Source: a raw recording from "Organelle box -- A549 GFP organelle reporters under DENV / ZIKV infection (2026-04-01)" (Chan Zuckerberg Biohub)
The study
Live human A549 lung adenocarcinoma cells, each well carrying one GFP-tagged organelle marker, were imaged in 3D every 6 h on a spinning-disk confocal, uninfected or after Dengue or Zika virus was added. With this marker there are 18 Dengue, 17 Zika and 18 uninfected fields, two wells each.

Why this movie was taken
It is one field of a systematic collection comparing organelles across conditions, not chosen for what it shows. Virus was added to this well; filming began a few hours later (exact delay and dose not given). Left: GFP-SEC61B, marking endoplasmic reticulum, as a maximum projection that may not span the full cell depth; gamma 0.7, fixed contrast, bright parts can saturate. Right: label-free phase reconstructed from brightfield, one plane. Four frames, at 0, 6, 12 and 18 h after the first; 0.352 µm per pixel. No channel reports which cells are infected. Cells can move, divide or detach unseen between frames. Bleaching, drift and focus are uncorrected; fields of one well may overlap and are not independent replicates.

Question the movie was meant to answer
Do the distribution and brightness of the ER marker, or cell shape and number, change over 18 h in the virus-exposed well, and how does this compare with uninfected and Zika wells?

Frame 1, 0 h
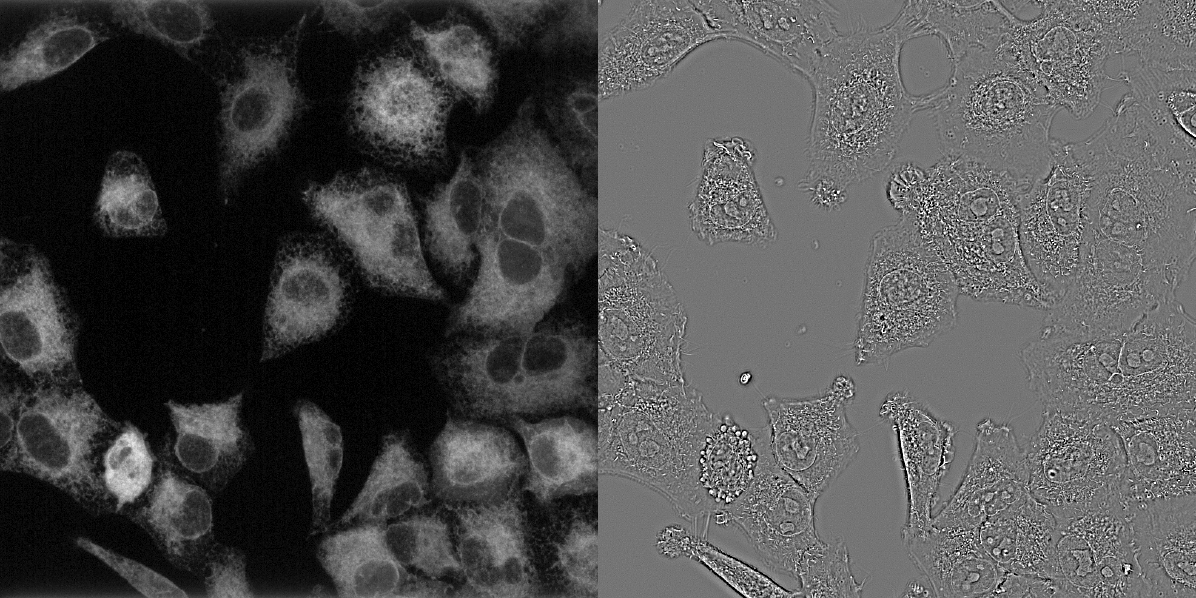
These A549 lung carcinoma cells carry GFP on SEC61B, a subunit of the translocon that threads newly made secretory and membrane proteins into the endoplasmic reticulum (ER). The marker shows one continuous membrane system in most cells: a rim around each dark nucleus, a dense perinuclear mass that is probably stacked sheets and crowded tubules, and a lacy network of tubules reaching the thin cell edge.

Dengue depends on this organelle. In other work, its RNA is translated at the ER into a polyprotein inserted through Sec61, its genome is copied in pockets of remodelled ER membrane, and new particles bud into the lumen. The experiment asks whether that use visibly redistributes the ER or harms the cells.

A few hours after virus addition, most cells are spread and attached in an incomplete sheet, with ER extending into their margins and no obvious collapse or dense juxtanuclear clump. Marker brightness already differs between cells, probably through expression and thickness, so a bright cell need not be infected. A few cells appear binucleate, such as the broad one above the gap-edge cell; the small isolated cell probably has one indented nucleus, since phase outlines only one. One compact cell is very bright and beaded with blebs, suggesting death or possibly division; nothing here ties it to virus.

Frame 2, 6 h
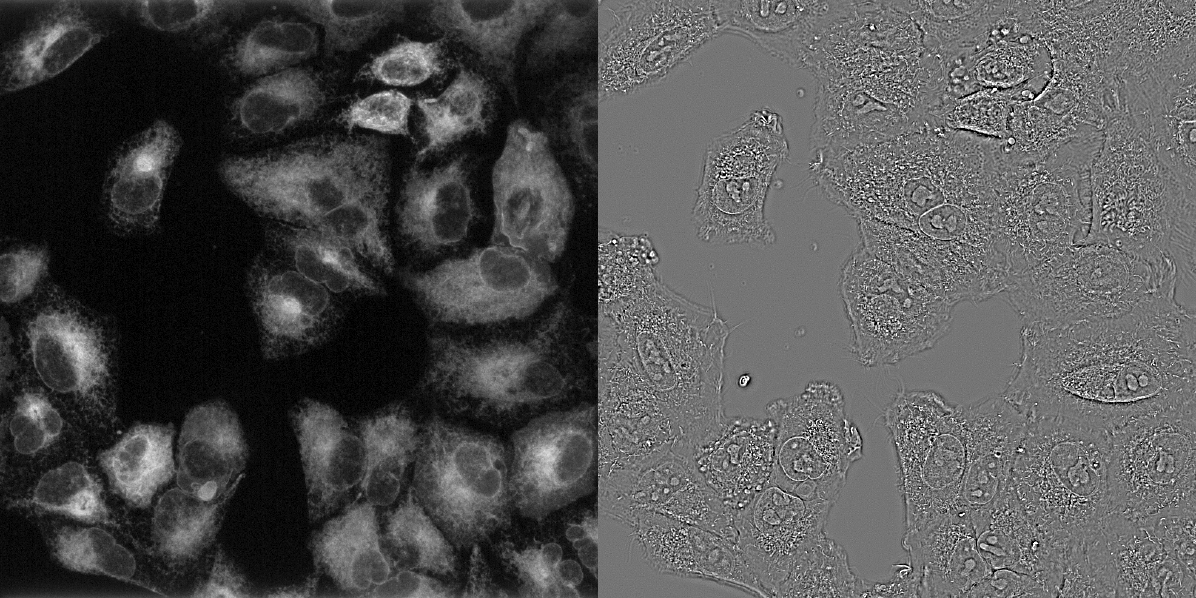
Some cells have begun concentrating ER beside the nucleus. The isolated cell, seen at 0 h with more evenly spread ER, now holds a dense SEC61B patch about 7 µm across against its single nucleus, while sparse tubules still reach its margins. At the gap's edge, two overlapping cells lie with lobed nuclei touching and a patch on each outer side. One cell stood there at 0 h, so they may be its daughters, though a neighbour could have moved in.

In other work, Zika and dengue gather ER into a compact mass that bends the nucleus into a bean shape, although dengue took up to 48 h to mature in astrocytoma cells (PMC8699624). Early dengue remodelling is therefore plausible but quick. Polarity during migration, ER stress or local thickness could look similar, and many neighbours keep diffuse ER.

The cells keep proliferating. Near the top, two very bright compact cells occupy the place of one bright spread cell, probably its daughters, and neither has a compact patch. Cells have also spread along the gap without obvious widespread loss. A bright, attached cell with residual surface blebs now sits where the blebbing cell was; if it is the same one, death is less likely.

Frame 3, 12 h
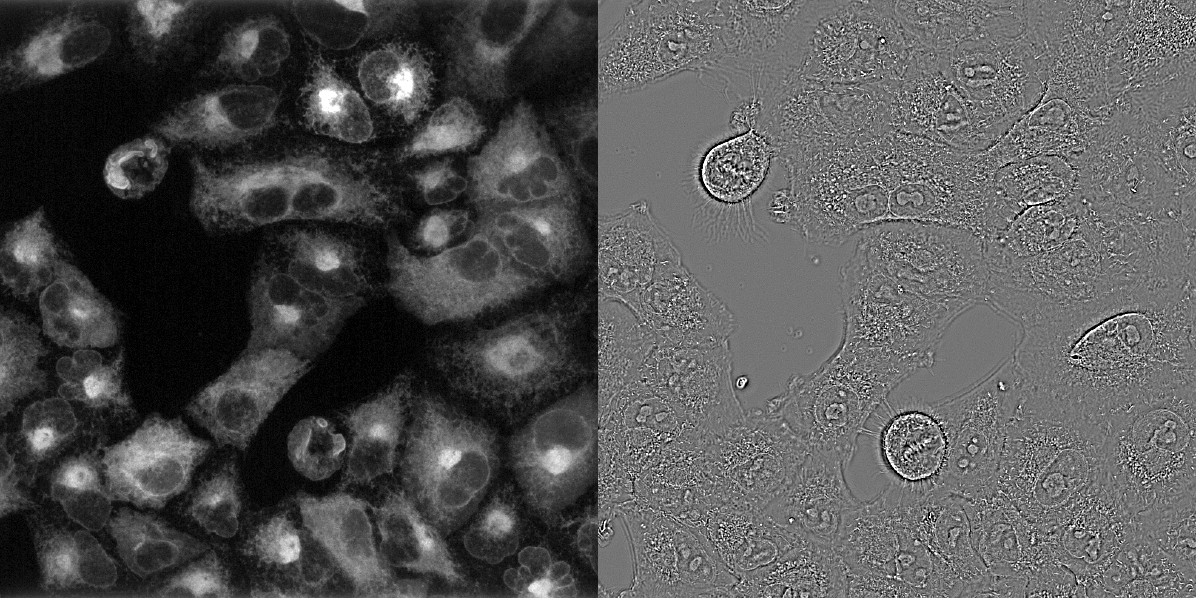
Juxtanuclear ER concentration has spread from a few cells to many. The gap-edge pair keep their SEC61B patches, now more compact and sharply bounded and still seated against indented or lobed nuclei. This persistence weakens passing migration polarity as an explanation. The two bright compact cells near the top, probably sisters with more evenly spread ER at 6 h, now also hold intense one-sided masses about 9 µm across. Patches brighten while average SEC61B signal over the tissue hardly changes and peripheral tubules look sparse, so existing membrane is probably being gathered inward, with little need for extra marker.

Asynchronous dengue remodelling fits, since the broad cell right of the gap and the binucleate cell keep diffuse ER. Crowding alone is an unlikely cause: sampled uninfected fields fill to a similar degree by this time with few such compact patches. ER stress remains possible.

Two cells have rounded up on retraction fibres, each with curled, dense ER masses at its periphery. The lower one has a bar-like central density resembling a metaphase plate, so it is probably dividing. The other, probably the formerly isolated patch-bearing cell, may be dividing or dying. The sheet shows no widespread loss, and a cell now bridges part of the gap.

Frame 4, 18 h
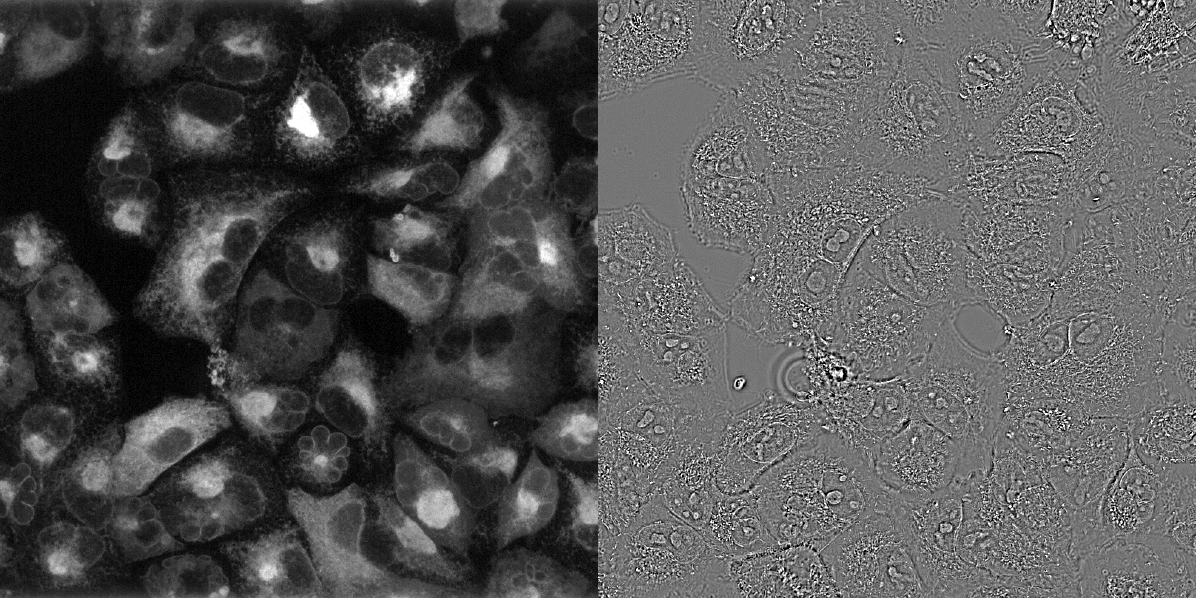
Concentrated ER now persists in many cells, and it does not stop them dividing. Where the upper rounded cell stood, two flattened cells lie back to back with lobed nuclei touching and a SEC61B patch on each outer side. They are probably its daughters, which makes division much likelier than death. If so, the patches were carried through mitosis or reformed afterwards. One patch has a small dark centre, like the ring-shaped ER masses that other work finds in Zika and dengue infection, with the centrosome closely associated in Zika-infected cells (PMC8699624).

The bright sisters near the top now pack SEC61B into saturated masses about 11 µm across. Yet the lower cell of the gap-edge pair, if correctly followed, has lost most of its patch and shows a smooth haze instead of tubules. Concentration may be reversible, or that cell's ER may be breaking down. The binucleate cell keeps spread ER.

Where the lower mitotic cell stood is one small cell whose flower-shaped nucleus rings a bright ER spot; it may have reassembled a lobed nucleus after mitosis, but no second daughter can be identified. Beaded ER-positive material in the gap suggests a fragmenting cell or shed remnants, but the sheet remains largely intact.

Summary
SEC61B sits in the translocon that threads new proteins into the ER. In other work, dengue uses this membrane to make its polyprotein, copy its RNA and assemble particles. At 0 h, most of these A549 cells spread their ER from the nuclear envelope into a lacy periphery around mostly smooth nuclei. By 6 h, some cells had gathered ER into a patch on one side of the nucleus. By 12 h many had, and by 18 h some patches were very bright, though neighbours kept diffuse ER and one cell probably lost its patch. Sparse peripheral tubules and an almost constant average signal suggest that existing membrane moved inward. How it moves is unsettled: in Zika-infected cells, one study found ER clusters converging without microtubules (PMC10754076), another that microtubules organise the compartment (PMC8699624). Lobed nuclei became common alongside the patches.

The cells kept migrating and dividing. A bright cell near the top was probably replaced by two by 6 h, and one rounded at 12 h by a patch-bearing pair at 18 h. The sheet grew from about two-thirds to nine-tenths of the field, with only one cluster of possible cell remnants.

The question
The movie answers the first part. ER distribution clearly changes: no compact juxtanuclear patches at 0 h, about 16 dense spots at 6 h and 30 or more at 12 and 18 h by one automatic count. Mean marker signal over the tissue stays within about 5% of its start while the median falls by about a sixth, so brightness is redistributed rather than raised; saturation, projection and cell thickness limit this. Cells become more crowded through division, migration or both, without widespread rounding or loss.

The comparison supports a link to virus exposure. In two uninfected fields, one from each well, the same count never exceeds three, although they fill in similarly. A field from the other dengue well goes from 1 to 45. Two Zika fields show fewer spots, reaching 14 and 26 by 18 h, some in rounded or globule-filled cells. The compact patch is therefore associated with both viruses, appearing more widespread in dengue here. Lobed and even flower-shaped nuclei, and occasional broad one-sided ER, also occur in uninfected wells, so these alone do not mark infection. With two wells per condition, few fields sampled and no infection marker, which cells are infected remains unknown.

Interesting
1. Nuclei fold around concentrated ER. At 18 h, one flower-shaped nucleus rings a small ER-positive centre where the lower rounded cell stood at 12 h. Lobing could reflect centrosomal pulling, membrane pressure or faulty nuclear reassembly after mitosis. Its presence in uninfected cells shows that virus is not required, though virus may add to it. Frequent imaging of DNA, lamin and centrosomes, with microtubule or dynein inhibition, would separate these.

2. Dense ER may pass through division. Both rounded cells at 12 h hold curled, bright ER masses, unlike two smooth rounded cells in an uninfected field, and the probable daughters at 18 h each carry a patch. The patches could be inherited or rebuilt; confidence is low to moderate. Photoconverting the ER before mitosis would distinguish them.

3. Two bright neighbours near the top condense their ER between 6 and 12 h. They are probably sisters, since one bright cell stood there at 0 h, and may share infection or high marker expression, which could itself reorganise ER; confidence is moderate for kinship, low for cause. Lineage tracking, viral RNA or NS3 staining, and endogenous ER markers would test this.

